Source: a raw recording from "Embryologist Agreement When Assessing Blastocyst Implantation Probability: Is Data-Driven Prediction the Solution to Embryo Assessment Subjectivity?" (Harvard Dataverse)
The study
The deposit holds 143 transmitted-light recordings, each of one human IVF embryo in a microwell. Its spreadsheets show that embryologists and a model graded the videos for implantation probability. There are no treatment or control groups; this embryo's grade and outcome are not given.

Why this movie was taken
It is one of many recordings collected for grading, not chosen for any particular event, and may be uneventful. It shows one living embryo in a round well of a time-lapse incubator (EmbryoScope-type, inferred). Grey is label-free transmitted light at one focal plane; the large ring is the well wall. There are 475 frames, about 15 min apart (slightly uneven), from 0.2 h to 118.8 h on the instrument's clock; frame 100 = 25.0 h, 200 = 50.0 h, 300 = 75.0 h, 400 = 100.0 h. Clock zero is not stated (inferred: insemination). Pixel size, insemination method and culture conditions are unknown. No stimulus is recorded. The compressed video was shrunk to 360 px, with labels blanked, fixed contrast and no registration; abrupt whole-field shifts in position, focus or brightness are probably from the instrument or handling.

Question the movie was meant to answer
How does this embryo's appearance change over the recording, and when does each visible change occur?

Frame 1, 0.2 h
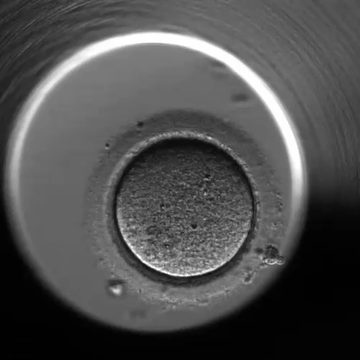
This is a human egg at the very start of development, a single large cell inside its zona pellucida, the glycoprotein coat that sperm must bind or, in ICSI, be injected through. The cytoplasm holds the maternal mRNAs, proteins and mitochondria that, from other work, run the first two or three days, until the embryonic genome takes over at about the 4- to 8-cell stage. Normally a fertilised egg completes meiosis II, extrudes a second polar body, forms two pronuclei and then cleaves without growing, so its cells get smaller before they compact and form a blastocyst. With no treatment here, the recording tests how far and how regularly this embryo follows that programme.

At 0.2 h the egg is one round, undivided cell with fine, even granularity and a few dark inclusions. It nearly fills the zona, leaving only a narrow perivitelline space. The zona is broad with a rough outer edge, and a small clump stuck to it is probably leftover cumulus or corona cells. No pronuclei are visible, as expected if the clock starts near insemination, since they usually appear several hours later. I cannot identify a polar body in this plane, so neither meiotic stage nor fertilisation can be confirmed yet.

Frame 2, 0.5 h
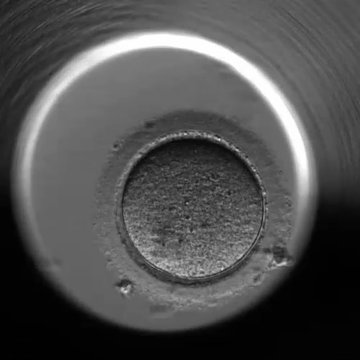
The egg shows no clear developmental step over these roughly 15 minutes. It remains one round, undivided cell, with no cleavage furrow, no pronuclei and no polar body I can identify. The whole field has shifted and the focal plane has changed slightly, so the crisper membrane, the narrower-looking perivitelline gap and the different pattern of cytoplasmic grains can't be read as swelling or as organelles moving.

If the clock starts at insemination, this quiet is expected. In other work on fertilised human eggs, the sperm factor PLCζ sets off repeated calcium rises that release the egg from metaphase II arrest, but the second polar body usually takes a few hours to appear, and pronuclei longer. Those signals would leave little trace in transmitted light, so this egg could be activating or still arrested. The smooth outline and evenly granular cytoplasm at least give no sign of lysis or collapse.

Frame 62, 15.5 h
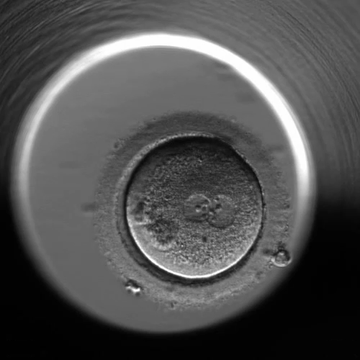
The egg has been activated and is now a zygote with two pronuclei, settling the earlier doubt about arrest and strongly suggesting normal fertilisation. None is discernible at 5.5 h. Two faint, touching pronuclei appear by about 7 h, then enlarge and sharpen through 15.5 h. In other work, maternal and paternal chromatin each gain a nuclear envelope, import protein and replicate DNA, while sperm-derived microtubules and dynein bring the pronuclei together. The timing fits a clock zero near insemination.

Several nucleolar precursor bodies are distinct by 10.5–13 h. By 15.5 h the visible ones lie mostly near the shared pronuclear border, probably because chromatin is polarising there ahead of the first mitosis.

Granular cytoplasm withdraws from the cortex, leaving a clearer rim by 13–15.5 h; mitochondria and other organelles are probably moving inward along microtubules. Rounded material at one edge, blurred from 3 h, may include polar bodies, but I can't count them. Both pronuclei persist, with no cleavage furrow.

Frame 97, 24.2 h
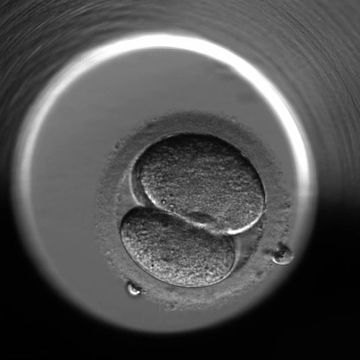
The zygote has completed its first mitosis and is now a two-cell embryo. Both pronuclei persist through 21.2 h, with their nucleolar precursor bodies mostly clustered at the shared border at 17–19.7 h. They fade at 21.5 h and are gone by 21.8 h, probably because CDK1–cyclin B activity dismantled their envelopes for mitosis. In other work on human zygotes, clustering parental chromatin at this interface helps the spindle capture both genomes, which remain partly separate until then.

The clear cortical rim fades by 21.2 h and is filled soon after pronuclear breakdown, so organelles have probably spread outward again as microtubules reorganised. This would help share mitochondria between the daughters.

The cell elongates by 23.5 h and furrows by 23.7 h, about two hours after breakdown. The furrow starts beside two rounded bodies, probably the polar bodies, seen more clearly since 20 h. By 24.0 h the furrow, presumably driven by an actomyosin ring, has separated two blastomeres, and perivitelline gaps open beside their junction. One looks larger, but a single plane can't establish unequal volumes. No daughter nuclei are discernible, and I see no obvious large fragments. If zero is insemination, this is fairly prompt cleavage.

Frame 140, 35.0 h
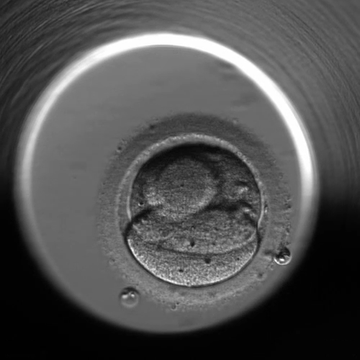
The embryo has entered its second round of cleavage. Two simple blastomeres are still present at 34.5 h. At 34.8 h the upper cell's outline doubles while the lower one looks whole, and by 35.0 h a smaller rounded cell and overlapping borders have replaced the two-cell outline. The upper sister therefore probably started first, with the other close behind. At least three blastomeres are present, possibly four; overlap in one focal plane prevents a firm count.

The two-cell interval, just under 11 h, is plausible for the second human cell cycle, when DNA must be replicated before mitosis. The blastomeres first shift against each other, then flatten into a broader contact by 27.7–29.7 h, probably through relaxing cortical tension and adhesion. This isn't compaction, since the cells stay individually distinct. Vague patchiness at 27.7–29.7 h may mark nuclei and clustered organelles, but I can't outline nuclei.

Small bodies at the cleft from 29.7 h could be polar bodies or fragments. The embryo remains within the zona without obvious enlargement, consistent with cleavage partitioning the egg's cytoplasm.

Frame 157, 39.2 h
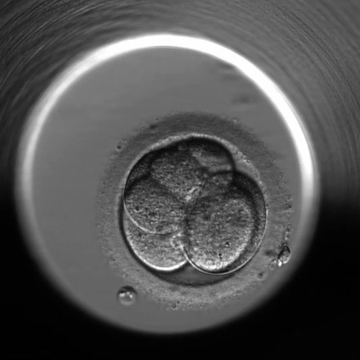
The embryo completes at least most of its second cleavage round early in this interval, then spends the rest rearranging its blastomeres. By 35.5–35.7 h the stacked outlines seen at 35.0 h have resolved into at least four rounded profiles, so both two-cell sisters have probably divided, within about an hour of the last clear two-cell view at 34.5 h. Such near-synchrony suggests the two sister cell cycles ran closely in step. Overlapping contours leave a fifth cell possible; if real, it could reflect an irregular division into three, but this plane can't settle that.

From 36.5 to 38.5 h the cells slide and deform against each other, slowing by 39.2 h. A rounded contour in the lower-left cell shrinks and disappears, more likely as a neighbour withdraws from overlapping it than through cell fusion. Cortical tension and cadherin adhesion probably drive this packing, which in other embryos often approaches a tetrahedron.

Borders remain distinct, so compaction has not begun. Small bodies persist at the central junction, but I can't outline nuclei.

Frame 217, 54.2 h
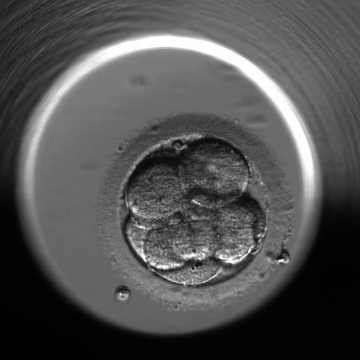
The embryo rests through an interphase, then enters its third round of cleavage. From 41.7 to 48.3 h the blastomeres keep much the same four-lobed arrangement and only shift slowly, probably while replicating DNA. Between 48.3 and 49.0 h they rearrange abruptly, a new notch divides the left side and extra, smaller profiles appear along the lower side, so the first of these divisions probably falls here, about 13 h after the four-cell stage.

A large central profile stretches and new borders appear beside it at 50.8–51.3 h, the outlines are irregular and crowded at 51.7 h, then separate rounded lobes form by 54.2 h. This suggests staggered divisions followed by cortical re-rounding and repacking. At least six blastomeres are visible, possibly seven or eight; overlap prevents a firm count. The brief flattening reverses and borders stay distinct, so it isn't compaction.

Small bodies at the periphery, including blebs along one margin from about 50 h, are probably fragments or polar bodies. The whole still fits inside an unenlarged zona. In other work, major embryonic genome activation occurs around now, but nothing here shows transcription.

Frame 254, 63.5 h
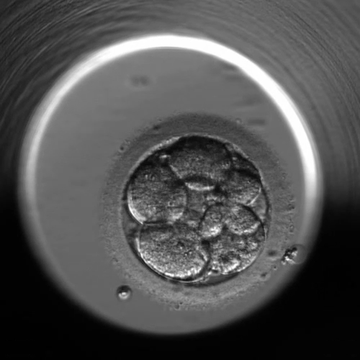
The embryo continues its third cleavage round, then sorts its blastomeres into a looser, visibly uneven arrangement. The large rounded upper cell is still whole at 55.2 h; by 55.5 h it has narrowed, blebs ruffle the surface above it and new profiles fill the gap beside it. Such abruptness makes a late division most likely, although a neighbour sliding into this plane could contribute. The cells then crowd together to 58.7 h and re-round by 59.5–60 h, probably as cortical tension rises again after division. That reversal again argues against compaction.

By 63.5 h roughly eight or more cells seem likely, but overlap and fragments make the count uncertain. Three large blastomeres sit opposite several smaller ones, which could reflect staggered cycles or unequal cleavage.

Small blebs at the lower right edge, present at 54–55.7 h, are most distinct at 57–60 h. By 62.5–63.5 h they no longer stand apart, and a coarsely granular, round-edged profile with bright inclusions occupies their place. An unstable cortex may have shed fragments that now overlie a small cell, or the blebs may have been drawn back into it. No lysis is evident in the larger cells.

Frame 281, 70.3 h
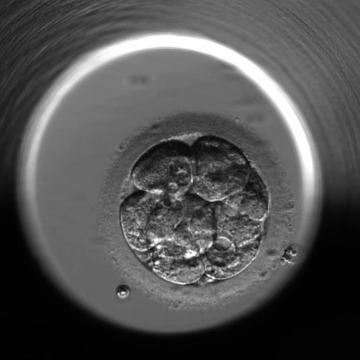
The embryo spends most of this interval in interphase, repacking its blastomeres, then begins what is probably its fourth cleavage round. The large lower-left blastomere shows a smooth ring like a nucleus from about 68 h. That ring is lost by 69.8 h, and several smaller profiles replace the cell between 70.0 and 70.3 h, the order expected if its nuclear envelope breaks down just before division. Neighbours sliding into the plane may add to the count. Roughly nine or more cells are plausible, but overlap prevents a firm number.

Before that, the upper cells slide slowly around the periphery and the central gap narrows, closing by 70.3 h, probably through shifting adhesion and cortical tension. Deep clefts still separate the upper cells, so compaction is not established, even though borders on the right have softened.

The lower-right granular profile gains a smooth, continuous edge by about 64–65 h. A sharp sphere appears inside it by 66 h, grows by roughly half and turns strongly refractile by 70 h while its neighbour's ring disappears, so it is probably a vacuole rather than a nucleus. In other work, vacuoles in human embryos are defined as nearly circular, membrane-bound, refractile inclusions [PMC9627164]. Small spheres in the upper-left cell at 70.3 h may be vacuoles too.

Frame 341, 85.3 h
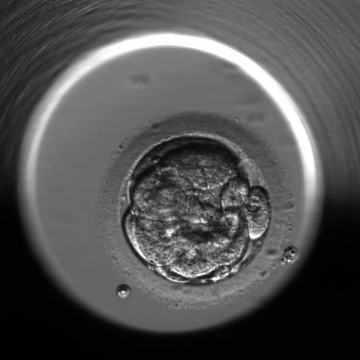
The embryo finishes much of its fourth cleavage round and then compacts into a morula. At 72.8–75.3 h it is still a set of separate lobes, with more small peripheral profiles than before, though overlap prevents a count. Internal borders blur from 77.8 h and the clefts grow shallower by 80.3 h. By 82.8–85.3 h most blastomeres form one mass drawn away from the zona at the top and right. Unlike the earlier brief flattening, this continues to the end of the interval.

In other work on human embryos, rising actomyosin tension at the cell–medium surface drives compaction, while E-cadherin holds the contacts together. Compaction here looks incomplete: an oval cell or large fragment, itself holding a smooth sphere, bulges at the edge from about 81.5 h and is left outside the mass by 85.3 h, with a smaller rounded profile beside it and debris along the lower rim. Weak contractility or adhesion could explain such exclusion. A lower-left notch persists, and no blastocoel is evident.

The lower-right sphere keeps enlarging to 72.5 h and is lost from view after 73 h. Another in an upper-left cell stays distinct into compaction, to about 81.5 h, so vacuolated cells can evidently join the mass.

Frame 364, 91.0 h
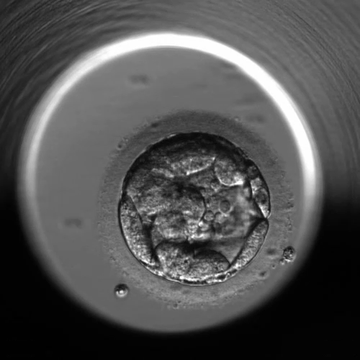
The morula begins to cavitate, becoming an early blastocyst. A cleft opens beside the right-hand cells at 86.5–86.8 h, rounds into a small clear space by 87.3 h, widens through 88.3–89.0 h and is a substantial cavity by 90.0–91.0 h. Clear clefts also open along the lower and left sides, though one plane can't show whether they connect. Its steady growth between stretched outer cells favours a blastocoel over simple loss of adhesion.

In other mammalian embryos, Na⁺/K⁺-ATPase moves sodium inward, water follows, and tight junctions hold the fluid. Such pressure probably flattens the lower-right and left cells into thin plates, likely nascent trophectoderm, while the mass pressed to the zona closes the upper perivitelline gap. Bulky inner cells may include inner-cell-mass precursors, but fate isn't visible.

The oval body left outside at 85.3 h now flattens into the cavity's wall, so it was probably an incorporating cell. Small round bodies at the cavity could be vesicles, fragments or cell blebs. The zona hasn't clearly expanded.

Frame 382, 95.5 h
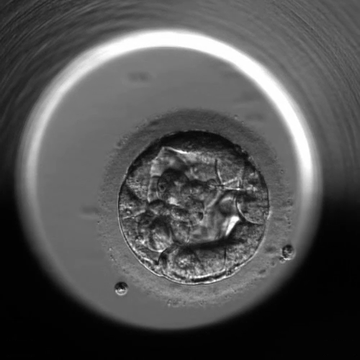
The early blastocyst loses most of its visible cavity, then refills it within about three hours. The blastocoel is still broad at 92.0 h, narrows at 92.3 h and is nearly gone at 92.5 h, when the embryo draws away from the zona at the top and bulges at its edges. Loss of so much fluid in about half an hour, with shrinkage at several edges, suggests a real collapse rather than a focus change alone. A junctional leak, perhaps as an outer cell rounds to divide, or actomyosin contraction could release the fluid; I can't see which.

Clear spaces reopen from 93.3 h and widen through 94.0–94.8 h. By 95.5 h they flank a central cluster of cells and the embryo again fills the zona, so the outer epithelium has probably resealed and resumed ion-driven pumping. Thin, straight borders between outer cells fit renewed tension. The central cluster may include inner-cell-mass precursors, but isn't yet a clear inner cell mass. A smooth round body, in the cavity since 91.3–91.5 h, survives the collapse and could be a vacuole, bleb or fragment. The zona remains thick, without clear expansion.

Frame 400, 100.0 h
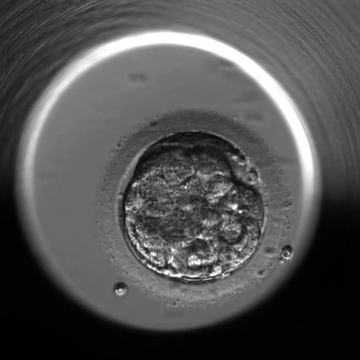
The early blastocyst's fluid gathers on one side, then it collapses a second time. From 95.5 to 97.8 h the cavity spaces flank the central cells and narrow unevenly. By 98.5 h cells occupy the former upper-left space while the right-hand one persists and widens. At 99.3 h only a single rounded lumen remains, with a smooth, taut border. The outer cells, stretched thin at 99.0 h, look thick around it, the side spaces have closed and the outline is already slightly smaller, so this is more likely the wall contracting around its remaining fluid than fresh expansion, though a change of plane may add to the abruptness.

By 99.5 h the lumen is nearly gone and by 99.8–100.0 h the embryo has shrunk from the zona at the top, left and upper right, where small round bodies, probably fragments, now lie exposed. Most of the fluid is lost in 15–30 minutes, far faster than ion pumping built the cavity. A junction probably opened, perhaps at a dividing or still poorly sealed outer cell, with cortical contraction helping expel fluid; myosin and junctions aren't visible. Repeated collapse suggests an immature or fragile trophectoderm seal, but not cell death. No inner cell mass is distinguishable, and the zona remains thick.

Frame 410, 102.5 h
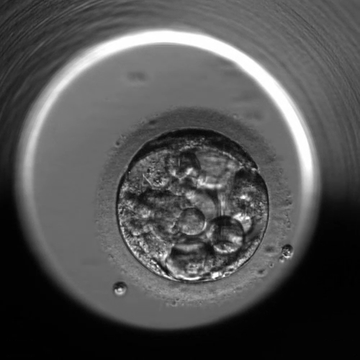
The early blastocyst recovers from its second collapse by pumping fluid back in. It still sits away from the zona at 100.5 h, but clear gaps open among the right-hand cells by 100.8 h and form an elongated space by 101.3 h. This widens through 102.5 h as the left shoulder rounds out and the upper-right gap closes over the small bodies exposed there. Refilling over roughly two hours, after a collapse of under an hour, supports a leak that resealed, followed by slower ion-driven water entry. It also shows that the outer epithelium stays functional.

Thin strands span the new space from 101.3 h, probably cells or contacts stretched as fluid separates them. Smooth, rounded profiles bulge into it along the lower side, sharpest at 102.5 h; they could be weakly attached cells, rounded dividing cells or vacuoles. The granular mass on the left may include inner-cell-mass precursors, but no compact inner cell mass is defined. The zona remains thick.

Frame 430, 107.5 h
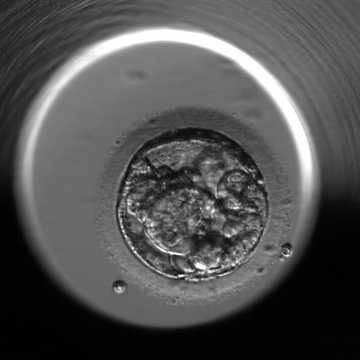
The early blastocyst loses its fluid a third time, then starts refilling in a new place. The central space is still open at 103.8 h, narrows through 104.0–104.5 h and is almost gone by 104.8 h, when the embryo pulls in from the zona, most clearly at the upper right, and small bodies are exposed there again. This loss takes about an hour, slower than the 99.3–99.5 h collapse, so a smaller junctional leak is possible, perhaps with cortical contraction.

Fluid reopens as a thin crescent along the lower left by 105.8 h, widens by 106.8 h, and the upper space also clears. By 107.5 h a thin outer cell layer, probably trophectoderm, is separated from a rounded, granular central mass. Resumed ion pumping is the likely cause. That mass is now a better inner-cell-mass candidate, although no marker shows fate and overlapping cells could mimic it.

Of the smooth spheres that faced the former cavity, the pale one merges into the central mass by 104.3 h, perhaps as a bleb withdraws, while a larger one near the lower right stays distinct to 105.0 h, through the fluid loss, and so could be a vacuole or rounded cell. The zona remains thick: repeated leakage has probably prevented sustained expansion.

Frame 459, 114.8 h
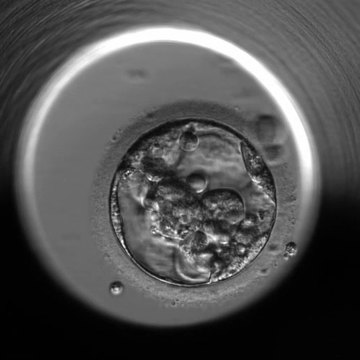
The early blastocyst pumps itself up, has a partial setback, then expands clearly for the first time. Fluid spaces enlarge through 110.0 h, when the embryo is a few percent wider. The upper one narrows by 111.3 h and is nearly lost by 112.3 h, but the lower-left one persists and the outline shrinks only slightly, so this is milder than earlier collapses. Fluid returns by 112.5 h and builds a large cavity by 114.8 h, with the embryo about a tenth wider than before expansion and the zona thinner. Ion-driven water entry now probably outpaces leakage, stretching the zona.

Pressure flattens the outer wall: the rounded upper-right cell becomes a thin plate, and the left trophectoderm stretches. The central mass loses its smooth outline and looks loose and lumpy, weakening my compact inner-cell-mass reading. A rounded cell and smooth spheres, possibly blebs or fragments, project into the cavity.

A blurred body appears on the outer upper-right zona at 109.8–110.0 h, during the first expansion, stays nearly unchanged through the setback, then enlarges into two lobes from 113.5 h as the embryo re-expands. Growth tied to expansion suggests cells or a vesicle squeezed through a small opening out of this plane, though none is seen and debris isn't excluded.

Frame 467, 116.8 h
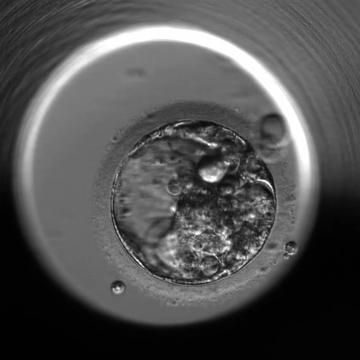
The early blastocyst has another partial collapse, then quickly re-expands. Its cavities are still wide at 115.0 h, but at 115.3 h the embryo has shrunk, and by 115.5 h the upper cavity is a small pocket and the outline is about a twentieth narrower, with no obvious gap opening at the zona. The stretched zona probably recoiled as fluid leaked out. Refilling is under way by 116.0 h and most of the lost width is regained by 116.5–116.8 h, faster than earlier recoveries, so the trophectoderm probably resealed promptly and kept pumping ions.

The left spaces then merge into one large blastocoel bounded by a very thin, stretched outer wall. The central cells, rounded together at 115.0–115.8 h, now lie against the lower-right wall, an eccentric position suited to an inner cell mass, though they remain broad and lumpy. A smooth, rounded body at the upper right at 116.5 h is smaller and displaced by 116.8 h, possibly a cell bleb or vacuole.

The two-lobed body outside the zona stops growing but barely shrinks during this collapse. No connection is visible. A herniated vesicle held in a narrow neck, or cells already outside, would behave this way, so its persistence doesn't rule out herniation.

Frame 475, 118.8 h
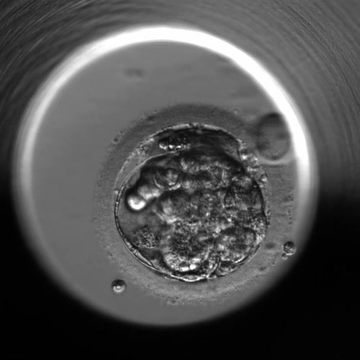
The blastocyst expands further, then suffers its most extensive collapse just before the recording ends. Through 118.0 h the blastocoel remains large and the embryo widens by a few percent, as ion-driven water entry probably still exceeds leakage. Between 118.0 and 118.3 h most of that fluid is lost: the cells crowd into a lumpy mass, a wide gap opens beneath the upper zona exposing a granular clump, probably excluded cells or fragments, and the zona recoils by roughly a tenth. A junction probably gave way under pressure, perhaps helped by cortical contraction. A small left pocket remains, with no clear refilling by 118.8 h.

A smooth, thin-walled sphere in the cavity grows until 118.0 h and then vanishes, suggesting a fluid-filled bleb or vesicle. The granular inner-cell-mass candidate loses definition in the crowd. The two lobes outside the zona enlarge and merge into one large, smooth vesicle as the embryo expands, then persist through the collapse. This second growth in step with expansion makes early herniation through a gap out of this plane the leading explanation; a narrow or sealed neck could keep it inflated. The gap itself isn't seen, so hatching isn't proven, and recovery can't be judged.

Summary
The embryo turns one egg into an epithelium that pumps fluid, starting largely on maternal supplies. Two pronuclei appear by about 7 h and are gone by 21.8 h, and cleavage gives two cells by 24.0 h. Both divide from 34.8 h, giving at least four cells by 35.7 h. A third, staggered round begins between 48.3 and 49.0 h, with uneven cells and blebs or fragments by 63.5 h, and a probable fourth starts by 70.3 h. Borders blur from 77.8 h, and most cells form an incompletely compacted morula by 85.3 h.

Fluid spaces open from 86.5–87.3 h, probably because outer cells pump ions and water follows behind tight junctions. The young blastocyst then alternates filling with collapse: marked losses at 92.3–92.5, 99.3–99.8 and 104.0–104.8 h, and partial ones near 112.3 and 115.5 h. Clear expansion comes only by 114.8 h. The most extensive collapse falls between 118.0 and 118.3 h, and recovery isn't seen. An inner cell mass remains a candidate. A vesicle growing outside the zona from 110.0 h is probably an early herniation, but no opening is seen.

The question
The movie answers this partly. Appearance changes from egg (0.2 h) to two-pronuclear zygote (7–21.2 h), two cells (24.0 h), second cleavage (34.8–35.7 h), multicellular stages, compacting morula (77.8–85.3 h) and cavitating embryo (from 86.5–87.3 h). The 102.5 h frame shows refilling, 114.8 h clear expansion and 118.8 h a collapsed blastocyst. Pronuclear breakdown, first cleavage, cavitation and the large collapses are clear. Later cell counts, most individual division times, fragment identity and the inner cell mass are not, because cells overlap in one focal plane. Times assume the instrument's clock, whose zero isn't stated. Implantation potential can't be read from this movie.

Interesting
1. The blastocyst collapses repeatedly, usually faster than it first fills, and often recovers. This suggests a trophectoderm seal that breaks and mends. Across other human embryos, collapse goes with lower euploidy and pregnancy rates, and its mechanism is unresolved [PMC10546075]. I'm confident of the larger collapses, but not their cause. Membrane and junction reporters with a fluorescent dextran in the medium, in donated research embryos, could show whether leaks occur at dividing cells; myosin inhibition would test contraction.

2. An oval cell or fragment holding a smooth sphere lies outside the compacting mass at 85.3 h and seems to join the cavity wall by 91.0 h, while a granular clump is left outside at 118.8 h. Late incorporation and exclusion may both occur, perhaps removing abnormal cells; elsewhere, leaving vacuolated cells out of compaction went with less mosaicism [PMC9627164]. Confidence is low to moderate; lineage tracing and single-cell sequencing could test it.

3. The body outside the zona grows while the embryo expands and holds its size during collapses. That ratchet fits cells or a vesicle squeezed through a narrow gap and trapped by its neck. I'm sure it is present and fairly sure it grows with expansion; herniation is likely but unproven. Focal stacks and membrane and DNA staining could reveal a zona breach.

